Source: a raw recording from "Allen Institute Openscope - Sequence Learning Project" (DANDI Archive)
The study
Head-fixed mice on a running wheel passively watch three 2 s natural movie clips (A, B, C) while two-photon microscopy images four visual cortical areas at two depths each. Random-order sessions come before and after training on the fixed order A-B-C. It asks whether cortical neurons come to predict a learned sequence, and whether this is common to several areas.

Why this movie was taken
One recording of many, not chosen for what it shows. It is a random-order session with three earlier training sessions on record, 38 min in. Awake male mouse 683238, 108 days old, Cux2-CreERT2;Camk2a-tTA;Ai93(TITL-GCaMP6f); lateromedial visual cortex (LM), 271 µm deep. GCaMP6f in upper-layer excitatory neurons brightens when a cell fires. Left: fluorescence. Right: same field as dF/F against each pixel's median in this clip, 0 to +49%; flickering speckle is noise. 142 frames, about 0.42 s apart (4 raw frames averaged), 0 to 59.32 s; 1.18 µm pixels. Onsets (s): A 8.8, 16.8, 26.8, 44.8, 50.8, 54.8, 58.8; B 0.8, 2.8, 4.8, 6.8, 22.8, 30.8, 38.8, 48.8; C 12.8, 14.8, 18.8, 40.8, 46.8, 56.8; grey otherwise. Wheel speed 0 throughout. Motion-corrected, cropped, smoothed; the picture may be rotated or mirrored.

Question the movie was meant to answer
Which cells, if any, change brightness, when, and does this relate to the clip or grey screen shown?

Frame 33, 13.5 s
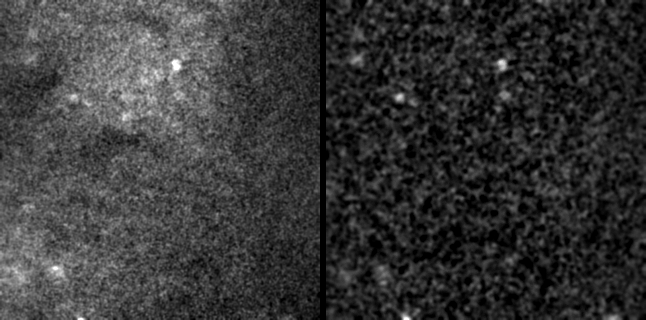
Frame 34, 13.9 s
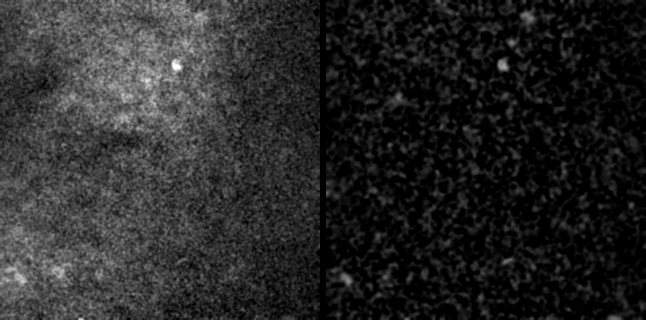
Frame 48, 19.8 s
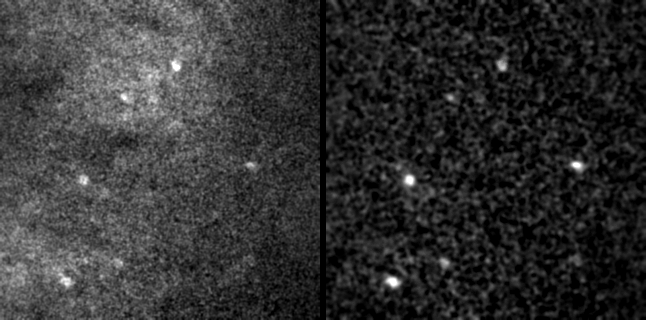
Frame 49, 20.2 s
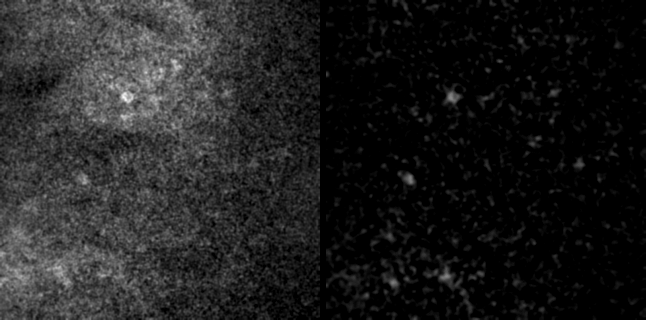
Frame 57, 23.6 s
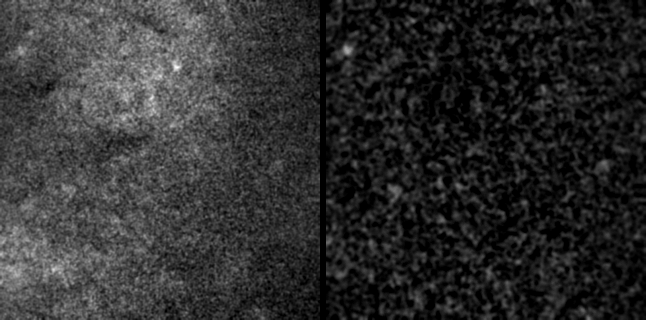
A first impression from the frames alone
New cells flash as A ends, every time, whether grey or C follows. Seen across the notes and frames: a neuron or small group newly lights at 10.9, 18.9, 29.0, 47.1, 53.0 and 56.8 s, about 0 to 0.3 s after each of the six complete As. Three of these As ended into grey and three into C. Background: training put B after A, and here B never follows A, so the trained successor is always missing. Inference: this could be a response to the missing or wrong successor, an offset response, or late-A content seen through sensor lag. The movie's apparent preference for C could partly be this post-A activity, because three of the six Cs follow A. The background rate of new flashes is high and each sample pools about 0.4 s, so chance is a real alternative.

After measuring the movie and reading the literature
More cells light up as clip A ends
In this one-minute recording from one mouse's visual cortex, more nerve cells than usual lit up just after movie clip A ended (six of six times), but 13 of the 14 cells did so only once, and nothing here shows that they were signalling a missing next clip.

The tests that matter most could not be run: A followed by B against A followed by something else, and the same cells before training. This LM field offers one A-to-B transition, with 1 onset against a mean of 1.44 per frame. The cause is therefore untested.

What is seen: soma-shaped flashes at six of six ends of clip A. Sixteen onsets fall in the samples just after A ends, where 5.9 are expected (p=0.007), while the ends of B, C and grey are at chance. No single A carries the excess, and noise normalisation leaves it in place. Motion does not explain it.

What narrows it: 60% of frames contain an onset, so six of six is only modestly unusual (p=0.037). Allowing for the other clips and phases that could have caught the eye, p runs from 0.05 to 0.84 with threshold. Fourteen cells contribute, and 13 of them start after only one A. The one that repeats also fires at other times.

The excess appears before grey (4,2,3; grey after other stimuli 0,0,0,3,2,2) and before C (1,4,2; otherwise 1,0,1). It therefore belongs to A's end, not to one successor. That fits a successor error, but also a plain offset response or A's last frames seen late. In the same field five days earlier, late A is raised at low thresholds (p=0.02-0.03) but not at strict ones, and in the main movie late A is not raised. Late content is therefore possible but not established. The post-A excess is weakly present in that earlier movie and absent in the third movie of this field and in two trained V1 mice: one of four random-order movies.

Could the processing have made it? Averaging four raw frames cannot create flashes, but it can move a late-A onset past A's end. Whole-field fluorescence is about 14% low late in A and recovers at its end, which may make flashes look newer by eye; background-subtracted traces keep the excess. A one-minute excerpt with six As makes chance a serious rival.

I put ordinary clip-driven or offset activity at 60%, chance at 30%, a missing-successor signal at 6% and artefact at 4%. The nearest paper opened, PMC12094227, describes offset-peaking clusters and no discernible omission response in mouse visual cortex. PMC8397750 describes sparse, variable movie episodes, and PMC10849505 finds omission but not substitution errors in V1. Nothing clearly new remains. No paper from this dataset was found.

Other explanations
1. Chance clustering with a flexible search (about 30%). FOR: search-corrected p 0.05-0.84; 13 of 14 cells contribute once; six As in one minute. AGAINST: leave-one-out and noise normalisation; weak repeat in 1 of 4 movies.
2. Signal of the missing or wrong successor (about 6%). FOR: the mouse had three A-B-C sessions on record, B never follows A here, and both grey and C show the excess. AGAINST: absent in 0 of 2 trained V1 movies showing it, and absent in the same LM field after one earlier training session plus 500 repeats. Tests needed but not possible: A-to-B against A-to-other (one A>B in this field: 1 onset, mean 1.44 per frame) and before/after training.
3. Imaging or averaging artefact (about 4%). Motion excluded. Brightness recovery at A's end may help flashes look new, but background-subtracted, noise-normalised traces keep the excess. Averaging 4 raw frames cannot create flashes but can shift late-A onsets past A's end.

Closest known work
Nearest: PMC12094227 (opened, passages): no discernible omission spiking in mouse visual cortex; explained by OFF responses and temporal expectation, with a cluster peaking at stimulus offset. Same: activity peaking as a stimulus ends. Differs: spikes, flashed images, a task. What is left as new here: only the same kind of event at the end of one movie clip in LM, unproven.
PMC10849505 (opened, passages): V1 L2/3 two-photon, trained grating sequence; raised activity for omissions, no significant error to substitutions. Differs: V1, 250 ms gratings, before/after training.
PMC8397750 (opened, passages): V1 responses to repeated movies are sparse timed episodes (median about 0.6 s) variable across trials. Differs: V1, GCaMP6s.
PMC12803279 (opened, passages): V1 oddball; about 10% of active pyramidal neurons detect deviants.
PMC10860604 (abstract opening only): pattern violations over days.

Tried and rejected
Repeating A-end group: 1 of 14 cells repeats; similarity within null. Dedicated post-A cell: (127,97) fires at other phases; its nearest match in the earlier session of the aligned field (correlation 0.83) has 1 of 6 onsets just after an A end (C+0.34 s). Late-A content as a firm explanation: withdrawn, because the rise is threshold-dependent in the earlier session and absent in the main movie. Motion, frame noise and a single dominating trial: do not explain it. Response to grey or C alone: not supported. General post-A burst after training: 0 of 2 random-order V1 movies.

